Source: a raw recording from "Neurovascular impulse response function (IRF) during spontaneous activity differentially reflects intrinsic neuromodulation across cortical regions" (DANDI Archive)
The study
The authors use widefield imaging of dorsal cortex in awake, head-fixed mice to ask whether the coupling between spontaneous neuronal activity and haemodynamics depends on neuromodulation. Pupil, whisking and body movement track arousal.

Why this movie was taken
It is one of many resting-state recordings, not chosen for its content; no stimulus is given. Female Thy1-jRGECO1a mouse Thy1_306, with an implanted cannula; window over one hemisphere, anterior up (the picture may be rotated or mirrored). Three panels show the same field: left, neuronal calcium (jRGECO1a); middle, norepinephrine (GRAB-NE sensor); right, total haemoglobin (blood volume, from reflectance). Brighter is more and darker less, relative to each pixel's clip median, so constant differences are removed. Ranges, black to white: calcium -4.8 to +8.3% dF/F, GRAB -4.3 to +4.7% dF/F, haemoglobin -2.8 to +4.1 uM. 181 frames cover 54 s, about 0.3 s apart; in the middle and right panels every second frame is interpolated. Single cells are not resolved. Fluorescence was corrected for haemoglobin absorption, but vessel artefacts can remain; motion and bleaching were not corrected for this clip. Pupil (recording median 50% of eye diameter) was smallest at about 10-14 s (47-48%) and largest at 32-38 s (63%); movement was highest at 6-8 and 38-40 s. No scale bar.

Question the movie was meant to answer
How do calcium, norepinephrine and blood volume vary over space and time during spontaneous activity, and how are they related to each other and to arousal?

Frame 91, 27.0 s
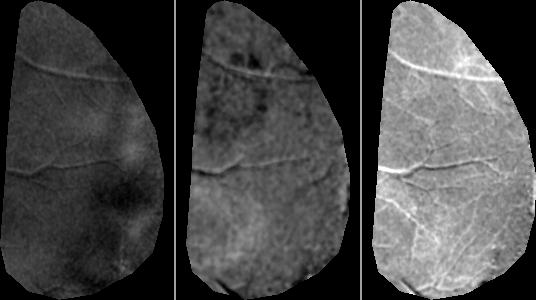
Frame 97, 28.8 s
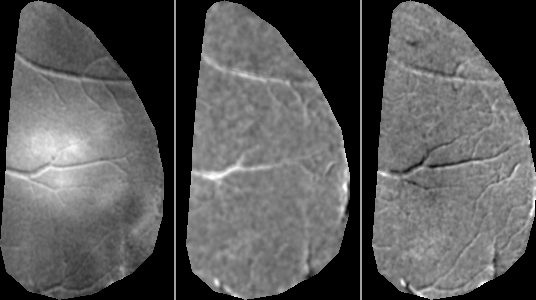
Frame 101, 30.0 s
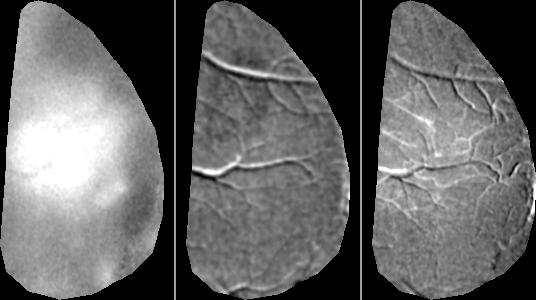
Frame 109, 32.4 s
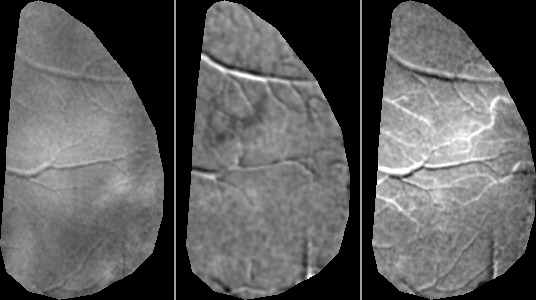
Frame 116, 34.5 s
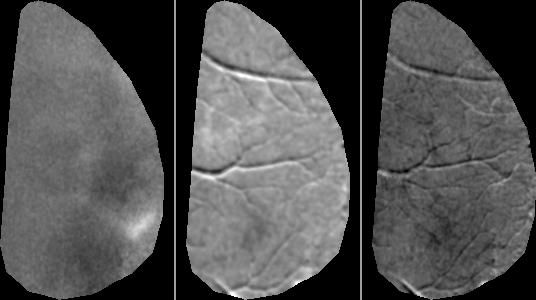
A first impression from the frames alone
Local and hemisphere-wide neurovascular relations have opposite signs in the same clip. Frames show arteries over active territories filling after local bursts (posterior 24.0 to 25.2 s, anterolateral 25.5 to 26.4 s, central 28.8 to 31.8 s). Yet blood across the whole sheet is highest just after shared calcium lows (27.0, 51.6 s) and often low while calcium is broadly raised and norepinephrine high (35.4, 45.6 s). The summary measured about r 0.55 locally at about 1 s lag and about -0.4 for the average. Inference: a local dilating drive sits on a shared vessel tone that neuronal activity does not set, plausibly neuromodulatory. Other clips gave a positive global relation, so the sign may depend on state.

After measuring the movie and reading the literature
Local and whole-hemisphere blood–activity links can oppose
In one of five one-minute mouse recordings, each patch of cortex gained blood after its own activity rose while blood over the whole hemisphere tended to fall after overall activity rose; norepinephrine can account for this reversal on paper, as the study's own stated result suggests, but in this recording that account depends on one six-second stretch.

Cortical vessels normally widen about a second after the neurons beneath them become active. The first reader noticed that in this clip the rule holds for patches of cortex but seems reversed for the hemisphere as a whole. The pixels bear this out for this clip. With the shared signal removed, block blood volume follows its own calcium at r 0.50, against 0.06 for mismatched blocks. The hemisphere averages correlate at -0.40 with a 2.1 s delay, and 141 of 157 blocks show both signs. The named moments at 27.0, 35.4, 45.6 and 51.6 s are right, but at 29-31 s calcium and blood are both high. Only one of three local examples is free of the shared rise.

The negative relation is modest (p 0.037 over searched lags, 0.19 at 0.9 s). Averaging defines what "global" means, and subtracting the average inflates the local correlation, but regressing it out still leaves 0.13-0.37 in five clips against at most 0.04. Interpolated frames are not the cause, nor are vessels or motion. The clip is 54 s of a 600 s recording, so the sign may be a feature of the excerpt: it reverses within other clips.

The local rule holds in five of five calcium clips; the mainly negative global relation in one of five, not including the same mouse's other clip.

The likeliest explanation is a missing variable. Norepinephrine rises with and after global calcium. Including it turns the global calcium weight positive in both clips where it was negative, and leaves positive calcium and negative norepinephrine weights in five of five, the latter beyond chance in three. So the claim that neuronal activity does not set the shared tone is too strong. But in the main clip this depends on one window: without 30-36 s calcium returns to -0.25 and norepinephrine to zero. Prediction of held-out data is poor there, low-pupil periods stay negative, and the largest surge came with norepinephrine at its median. Blood also rises after 16 of 20 calcium lows, mostly alongside the calcium rebound; 14 of 20 remain after removing calcium and norepinephrine. Cause is untested: the blockade recordings were not available.

The mechanism is already the dataset's stated result, and a local plus pupil-linked global split, with a noradrenergic source suggested, was described in 2016. What remains is a clear but single-clip illustration of opposite signs.

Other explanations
1. Slow arousal state with autonomic, respiratory or cholinergic tone, NE only a marker. For: pupil does nearly as well as NE in the main clip (R2 0.19 versus 0.21). Against: worse in 774 (0.30 versus 0.46). Not excluded; about 30%.
2. Dilation after a hemisphere-wide calcium low (rebound or microstate). For: HbT rises after 16 of 20 calcium troughs across five clips, 17 of 20 after removing NE; significant in 3 of 5 clips after NE removal (main, 839, 847). Against: calcium itself rebounds 1.3-3.1% in the same 0.6-1.8 s, and after removing calcium and NE only 14 of 20 rise; what is left is modest (main +0.49 uM p 0.03, 839 +0.50 p 0.02, 896 +0.19 p 0.05; 847 and 774 not significant), uncorrected for five clips. Calcium peaks, as a comparison, give 11 of 18 rises, 9 of 18 after removing both. About 12%.
3. Residual haemoglobin absorption in the fluorescence. Against: it predicts a zero-lag effect and main-clip calcium-HbT is 0.05 at zero lag; mutant sensor-HbT is +0.16. Vessel-shaped posterior GRAB brightening in the frames suggests some over-correction, so the NE panel is not clean. About 7%.
4. Motion. Against: main-clip motion component correlates at most 0.11 with the global signals, and the negative survives (-0.28). It is larger in 896 and 774 (up to 0.41 and 0.45), and motion regression lowers 847 from 0.74 to 0.48. About 3% for the main clip.
5. Chance in a 54 s autocorrelated clip: p 0.037 for the searched lags, 0.19 at 0.9 s. About 15% for the negative sign.
6. Global subtraction creating the local positive. Against: mismatched blocks do not show it. Subtraction does inflate r (839 0.59 versus 0.15 to 0.16, 847 0.53 versus 0.13).

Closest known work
Nearest: source dataset record, dandiset 001543 (opened). Same: calcium plus constricting NE explains spontaneous blood signals, and calcium alone fails at high arousal. Left as new: only the explicit opposite signs for local and global parts in one clip.
PMC4922613, Pisauro et al. 2016 (passages opened). Same: awake mouse haemodynamics split into a local neural part and a global part tied to pupil, noradrenergic source suggested. Differs: visual stimulation, no simultaneous calcium or NE.
PMC11209646, J Neurosci 2024 (passages opened). Same: voltage and haemodynamics differ in their link to pupil; negative pupil-haemodynamic correlations in frontal and motor regions, NE constriction offered (citing Bekar 2012, Turner 2022). Differs: regional, not local versus global; no NE sensor.
PMC3519408, Bekar et al. 2012 (not in the open collection): known here only through that citation.

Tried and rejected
Interpolated frames as the source: measured frames alone give the same values. Vessels, motion and any one 4.5 s window as the source of the negative correlation: it survives. Haemoglobin crosstalk: wrong lag. A negative global relation as a general rule: rejected, 1 of 5 clips. NE as a full account of the main clip: not held; single-lag partial correlation leaves about -0.15 to -0.24 at 2.1 s, and the model flip is lost without 30-36 s. Sign set simply by high or low pupil: not held; in the main clip the calcium weight is more negative at low pupil (-0.96 versus -0.05), opposite to what constriction at high arousal would predict, and 839 and 847 are more positive at high pupil.

